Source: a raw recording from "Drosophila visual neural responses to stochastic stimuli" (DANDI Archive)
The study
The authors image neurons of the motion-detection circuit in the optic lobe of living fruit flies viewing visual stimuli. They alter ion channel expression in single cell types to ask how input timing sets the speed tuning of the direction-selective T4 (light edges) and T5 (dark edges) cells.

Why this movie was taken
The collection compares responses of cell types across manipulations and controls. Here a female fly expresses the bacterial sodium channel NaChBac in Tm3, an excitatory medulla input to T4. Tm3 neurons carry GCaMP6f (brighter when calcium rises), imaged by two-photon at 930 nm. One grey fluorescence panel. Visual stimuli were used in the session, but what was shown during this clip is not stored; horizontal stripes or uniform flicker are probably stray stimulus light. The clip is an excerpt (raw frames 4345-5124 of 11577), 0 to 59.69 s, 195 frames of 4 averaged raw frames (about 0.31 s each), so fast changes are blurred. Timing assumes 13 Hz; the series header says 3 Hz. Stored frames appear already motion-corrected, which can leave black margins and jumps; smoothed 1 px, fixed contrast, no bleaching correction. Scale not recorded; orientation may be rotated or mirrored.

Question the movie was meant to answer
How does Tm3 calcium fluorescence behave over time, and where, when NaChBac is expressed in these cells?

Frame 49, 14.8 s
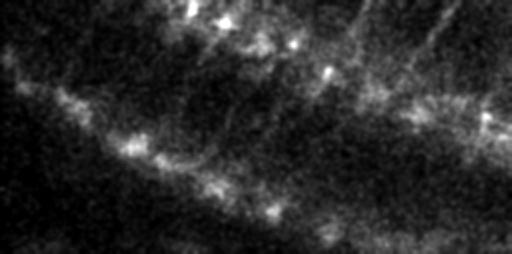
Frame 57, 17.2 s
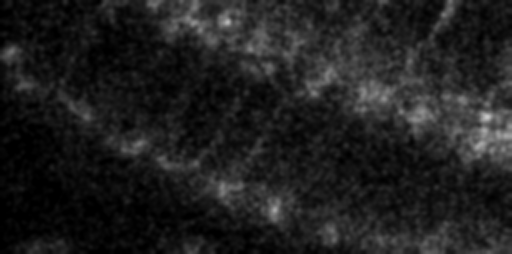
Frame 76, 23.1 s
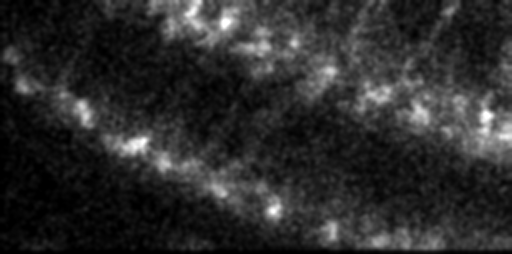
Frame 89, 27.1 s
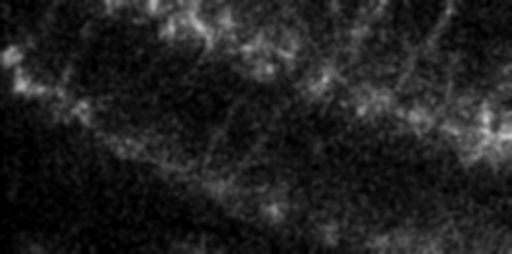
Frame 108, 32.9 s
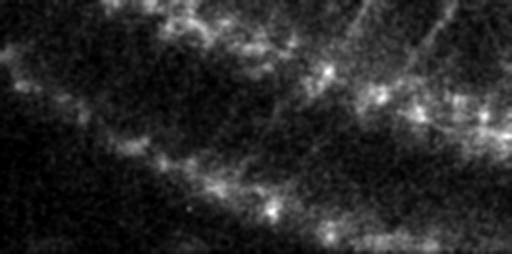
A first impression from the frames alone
Tip-side Tm3 cells flare during the population trough, and the flare can go missing. While most Tm3 arbors are near their lowest calcium, the tip-side arbors are among the brightest at 8.3 s and 30.5 s, and the notes describe a similar burst at 40.0 s. The expected flare near 50 s is absent although the sixth general rise still comes on time. A tip flare at 55.4-55.7 s falls during a raised state. The tip therefore has a looser relation to the 10 s rhythm than its neighbours. Known: L1-driven Tm3 cells respond to brightness increments inside their own receptive field. Inference: these cells may see another stimulus phase, respond to more than one event per cycle, or produce intermittent NaChBac-assisted events near threshold. An intermittent all-or-none failure would be more interesting than a simple phase offset.

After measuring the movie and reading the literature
Edge cells brighten off-beat, probably seeing different light
At one edge of the imaged patch, fly visual neurons brighten in at least three of six quiet periods of their neighbours, with no more timing than chance would give; the cause was not tested, but cells watching another part of the scene is likelier than cells firing and failing on their own.

What was not tested comes first: the stimulus, eye position, darkness and a static marker are all missing, so the cause of these flares is inferred.

What is seen: in this one fly, Tm3 arbors at the left tip of the thin stratum do not follow the shared 10 s rhythm. The tip is high in its own range at 8.3, 30.2 and 40.0 s while the far stratum is low, is blank near 50 s, and is bright at 55.4 s. In four of six troughs its maximum exceeds 2 dF/F; one is absent (0.29), one weak (0.98). The 8.3 s case is weak, because the far strip was still decaying; a strict detector keeps only 27.7-31.1 s. Drift, margins, saturation and pattern match do not explain the flares, though local offset reaches 3 px at 30.5 s. Averaging four raw frames blurs timing but cannot make one end bright while the other dims; the one-minute excerpt limits us to six troughs.

Is it special to troughs? No. Circular shifting predicts 13.3 off-phase frames; 12 are seen. The tip is simply unrelated to the population. Nor is it one unit: each event uses another overlapping patch, and the broad-stratum spot belongs mainly to cells further in. Nineteen peaks range from 0.73 to 4.51 without an obvious gap, which speaks against all-or-none events, yet six troughs cannot exclude failure.

Local visual drive, about 60%, fits compact columnar patches and order along the strip. Of eight events tested, three have slopes excluding zero, one strongly. In the Mi1-cac-RNAi fly, without NaChBac, six of six waves are ordered, in both directions, showing that the measurement works and that such waves do not need NaChBac. Against this reading, an uncoupled end occurs in two of two usable NaChBac fields and none of two others, a repeating stimulus should also repeat at the tip, and one of two events tested in the second NaChBac fly shows no order. NaChBac-assisted events therefore stay at about 15%. Retinal movement, known to shift receptive fields (PMC10103069), gets the same, because the responding boundary moves between epochs.

The source paper could not be opened and the record does not mention this. What remains is an uncoupled edge patch in two NaChBac fields: worth matching to the stimulus file, not yet a phenomenon.

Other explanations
1. NaChBac-assisted intermittent events, about 15% (raised after). For: 2 of 2 usable NaChBac fields against 0 of 2 others; one clear blank trough (0.29) and one weak one among maxima otherwise above 2, so failure is not excluded by six troughs; NaChBac commonly makes plateau depolarisations (PMC12487611). Against: 19 peaks spread over 0.73-4.51 without an obvious gap, a different patch each time, multi-column coherence. 
2. Retinal or body movement shifting receptive fields over a screen edge, about 15%. For: the responding boundary moves (epoch 4 dF/F 0.5-1.7 at x60-180 against 1.4-4.8 in epochs 2, 3, 5; 1.1-3.1 in epoch 6); retinal movement shifts receptive fields in this animal (PMC10103069). Against: eye position unrecorded, so untested. 
3. Local inhibition or adaptation between tip and middle, about 5%: epoch 4 sparing follows the 27.7-31 s flares, a single case. 
4. Focus, drift or registration, about 4%. For: margin jumps near 30 s, local offset up to 3 px at 30.5 s, weakest pattern match (0.80) at 8.3 s. Against: margin 0 at 8.3, 40.0, 55.5 s; match 0.94-0.95 at 30.2-40 s. No static marker exists to settle it. 
5. Shot noise or display scaling, under 1%: large flares are 8 or more quiet sd, though quiet sd understates noise in bright frames.

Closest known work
Nearest opened: PMC10103069 (passages). Same: movement of the Drosophila retina shifts visual receptive fields and small movements activate visual neurons, a route to local, schedule-independent activity. Differs: LC14 and tangential-cell recordings, not Tm3 calcium. Left as new: only the description of an uncoupled edge patch of Tm3 in 2 NaChBac fields. 
PMC13211874 (opened): calcium responses and receptive fields of C2, C3 and Mi1 to flashes, edges and noise bars. Same: columnar stimulus-driven calcium. Differs: no Tm3 off-phase patch. 
PMC5435463 (opened): Tm3 has wide collaterals in M1 and M5 and a place in retinotopic medulla. Differs: anatomy only. 
PMC12487611 (opened): NaChBac in Kenyon cells, plateaus reviewed. Differs: other cells, reduced calcium. 
PMC5737883 (opened): cites Mi1/Tm3 recordings; no matching result. 
PMC10882054 (not opened): variable Tm9 across columns.

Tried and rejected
First drift script failed on a library argument, rewritten (then 11). Phase clustering: tip R=0.25 (p~0.34), but mid-strip also R=0.27 (p~0.24), so it does not discriminate; autocorrelation and the shift null carry the point. Block detector: flags 0.48 and 0.35 of blocks in rec_15982914 and the slo movie, read as noise and motion losses and not used, though that reading was not tested. Contiguous detector missed rec_15982196 because its reference included the tip; replaced by end against far half. The far end of main also shows 12 off-phase frames, but against 39.2 expected, and these are trailing or dip frames. The first draft's claim that grading excludes failure was dropped.

